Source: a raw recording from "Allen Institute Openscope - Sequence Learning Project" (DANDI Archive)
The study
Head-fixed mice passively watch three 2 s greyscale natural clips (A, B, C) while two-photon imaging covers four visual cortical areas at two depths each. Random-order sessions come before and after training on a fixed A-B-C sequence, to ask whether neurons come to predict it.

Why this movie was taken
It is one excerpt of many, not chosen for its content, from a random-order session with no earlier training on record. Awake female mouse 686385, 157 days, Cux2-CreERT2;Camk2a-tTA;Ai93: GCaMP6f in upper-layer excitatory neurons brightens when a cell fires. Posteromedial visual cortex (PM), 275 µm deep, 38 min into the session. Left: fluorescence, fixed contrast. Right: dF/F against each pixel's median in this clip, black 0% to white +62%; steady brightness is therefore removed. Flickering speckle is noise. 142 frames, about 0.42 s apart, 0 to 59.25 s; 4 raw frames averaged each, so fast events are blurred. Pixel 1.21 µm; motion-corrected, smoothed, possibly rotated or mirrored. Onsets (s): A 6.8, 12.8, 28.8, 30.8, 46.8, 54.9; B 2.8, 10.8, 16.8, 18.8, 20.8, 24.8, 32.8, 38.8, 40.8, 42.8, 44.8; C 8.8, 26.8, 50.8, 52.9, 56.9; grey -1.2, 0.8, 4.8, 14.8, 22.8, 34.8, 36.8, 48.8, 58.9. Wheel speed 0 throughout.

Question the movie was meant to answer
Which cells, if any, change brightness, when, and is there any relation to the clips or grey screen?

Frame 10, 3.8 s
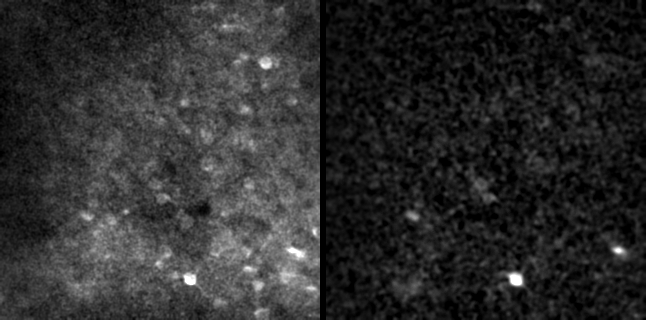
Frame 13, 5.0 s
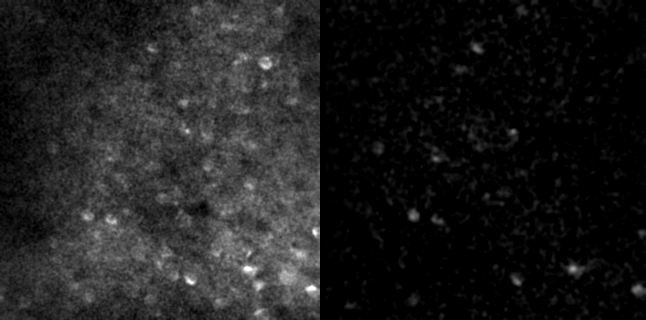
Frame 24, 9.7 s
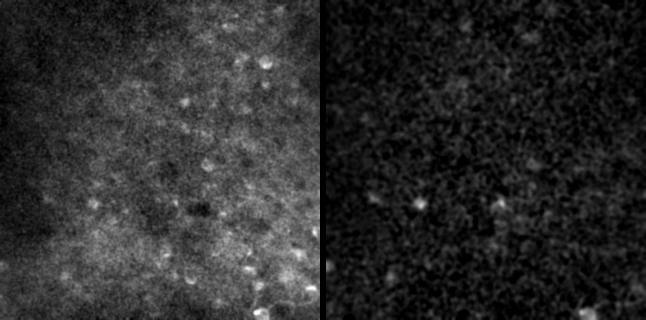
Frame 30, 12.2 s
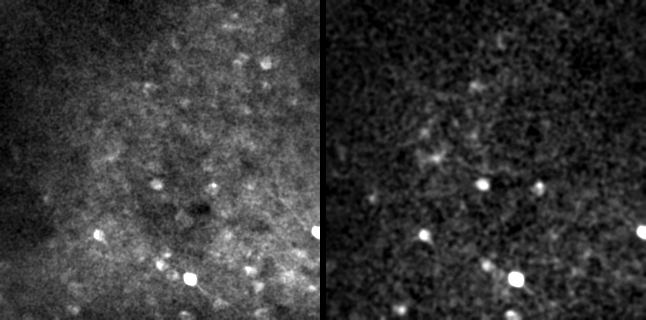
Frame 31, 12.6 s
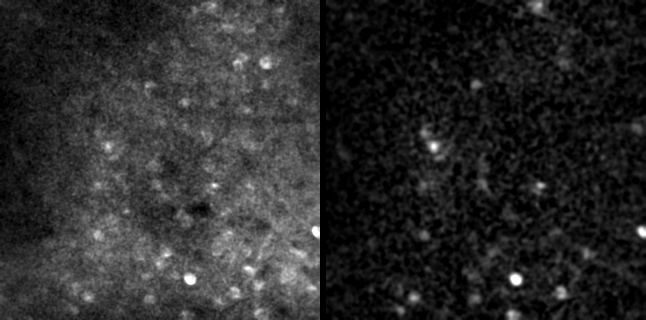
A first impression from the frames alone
A two-neuron pair fires in grey, often almost alone, and a quiet network by itself does not recruit it. Seen: the pair is bright in every testable grey (1.7, 6.7, 15.1-16.8, 25.2 carrying into B, 37.0 and 50.4 s), often with nearly all other cells dark, and fades in clips. When the field is equally silent in clip A (13.4, 48.7 s) or late in grey (38.7 s), the pair stays dark. Inference: simple release from network activity is therefore not enough. Preference for a uniform screen, clip-offset drive or release from specific surround suppression fits better. Cells suppressed by contrast are known in mouse visual cortex, but this pair's strength and near-exclusivity stand out.

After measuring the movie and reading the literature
Two neighbouring neurons fire during blank screens
In one minute of recording from a mouse's higher visual cortex, two neighbouring neurons burst almost only while a blank grey screen is shown and stop when a movie clip returns; four days later two cells at the same place do the same, more weakly.

The cause could not be tested: pupil, gaze, contrast and luminance are not available, and only one minute per day was seen.

What is seen is firm. Two neighbouring somata in posteromedial visual cortex stay near baseline through the clips, apart from decaying tails, and burst to 60-80% dF/F in grey. P1 rises in 7 of 7 grey and 1 of 22 clip epochs, P2 in 6 of 7 and 1 of 22. A blind search ranks them first and second of 110 cells and no other passes, whatever the lag or detector threshold tried. Neuropil subtraction and motion do not explain it. Four-frame averaging blurs onsets and the display ceiling trims peaks, but neither can make cells follow 2 s epochs.

The first account needs trimming. The first rise comes 0.24 to 2.2 s into grey, so these are not simple responses to the end of a clip. In the 4 s grey at 34.8 s the pair was silent for half the time. One cell can fire alone, and in the first grey periods several others were active.

That quiet alone is not enough holds on this day: rises followed low activity in 0 of 10 clip and 6 of 6 grey epochs. Four days later the same test is not significant, 1 of 15 against 2 of 6.

The same tissue was recorded four days later, after one training session. The fields register, and the two best grey cells of 74 lie within 5 px of the expected places. The repeat is weaker: P2 rises in only 4 of 7 grey epochs, and with other thresholds the pair ranks third and fourth or P2 is missed. Identity rests on position.

The simplest reading is two stimulus-suppressed, blank-preferring excitatory cells, whose signal falls at about indicator speed when a clip starts. Suppression itself, as opposed to loss of a drive, is inferred. Their rises coincide within grey more than a shared time course predicts on both days (p 0.006 and 0.02); shared arousal could do this as well as a connection.

Such cells are known. Interstimulus-tuned neurons form part of 'offsembles' in layer 2/3, and about 10% of V1 cells were grey-selective in a sequence study that did not follow single cells. Cells passing the grey test occur in 2 of the 4 movies from other fields. No paper on this dataset was found. What remains is small: in PM, with natural clips, two cell positions keep this preference over days. This speaks for two cells in one mouse, not for PM.

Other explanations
1. Clip-offset (OFF or rebound) response, about 0.12. For: rises 0.24-0.8 s after clip end at 5.0, 15.1-15.5 and 49.6 s. Against: bursts 1.2-2.2 s after clip end at 24 and 37 s, and a second rise at 16.8 s; clip-to-clip switches hardly ever drive them.
2. Arousal, pupil or eye movement tied to grey, about 0.12. Wheel 0 throughout; not testable here.
3. Low network activity alone, about 0.04. Day 1 speaks clearly against (0 of 10 quiet clip epochs, 6 of 6 quiet grey epochs; linear weight of population -0.05 against 9.3 for grey). Day 5 does not settle it: 1 of 15 against 2 of 6, p 0.18.
4. Artefact or chance picking, about 0.02. Projection: the left panel was measured, not the dF/F panel. Averaging 4 raw frames blurs onsets by 0.42 s, so boundary rises are ambiguous, but cannot create 2 s epoch selectivity. Display ceiling trims peaks. Excerpting: the minute was not chosen for content, and the same positions recur in a second excerpt.
5. Day-5 cells are different neighbours: unlikely; nearest alternatives are 9.5 and 19.8 px away with AUC 0.47 and 0.68. Identity rests on position only.

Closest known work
Nearest: PMC11015011 (opened, passages only), Nat Commun 2024, awake mouse visual cortex layer 2/3, gratings. Neurons 'tuned to interstimulus periods' are 38% of offsembles, an 'interstim ensemble' exists, and offsemble calcium decays faster during the suppressing stimulus. Same: cells active between stimuli and shut off by them, as a group. Differs: gratings, and no day-to-day tracking of interstimulus cells in the passages read.
PMC10849505 (opened, passages only), bioRxiv: L2/3 V1, 9.4% of cells grey-selective before and 10.3% after sequence training; some fire about 300 ms into grey, others ramp. Differs: V1, gratings, and single cells not tracked across days.
PMC5289925 (opened, passages only), Cell Rep 2017: surround suppression in V1 cells over 14 days, stable in highly active cells. Differs: no blank-preferring cells in the passages read.
PMC8397766, PMC8397750 (opened, passages only): chronic movie imaging with grey intervals; no grey-preferring cells in the passages read.
PMC7591255 (abstract only): VIP inhibitory cells suppressed by contrast.
Left as new: the same two positions in PM, with natural clips, keeping grey preference over 4 days. Suppressed-by-contrast cells in retina, LGN and V1 are recalled, not tested.

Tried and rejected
Neuropil over-subtraction, motion, repeated frames; chance picking; low-activity release, rejected on day 1 only; strict offset response, on latency; one cell plus its own process, since each fires alone at times. Several grey ROIs in rec_16015198 are treated as one cell: traces correlate 0.97-0.99. Grey preference correlates across days in 28 matched cells (r 0.77; 0.64 without the pair); not pressed, because it mixes clip with grey preference and uses coarse matching.

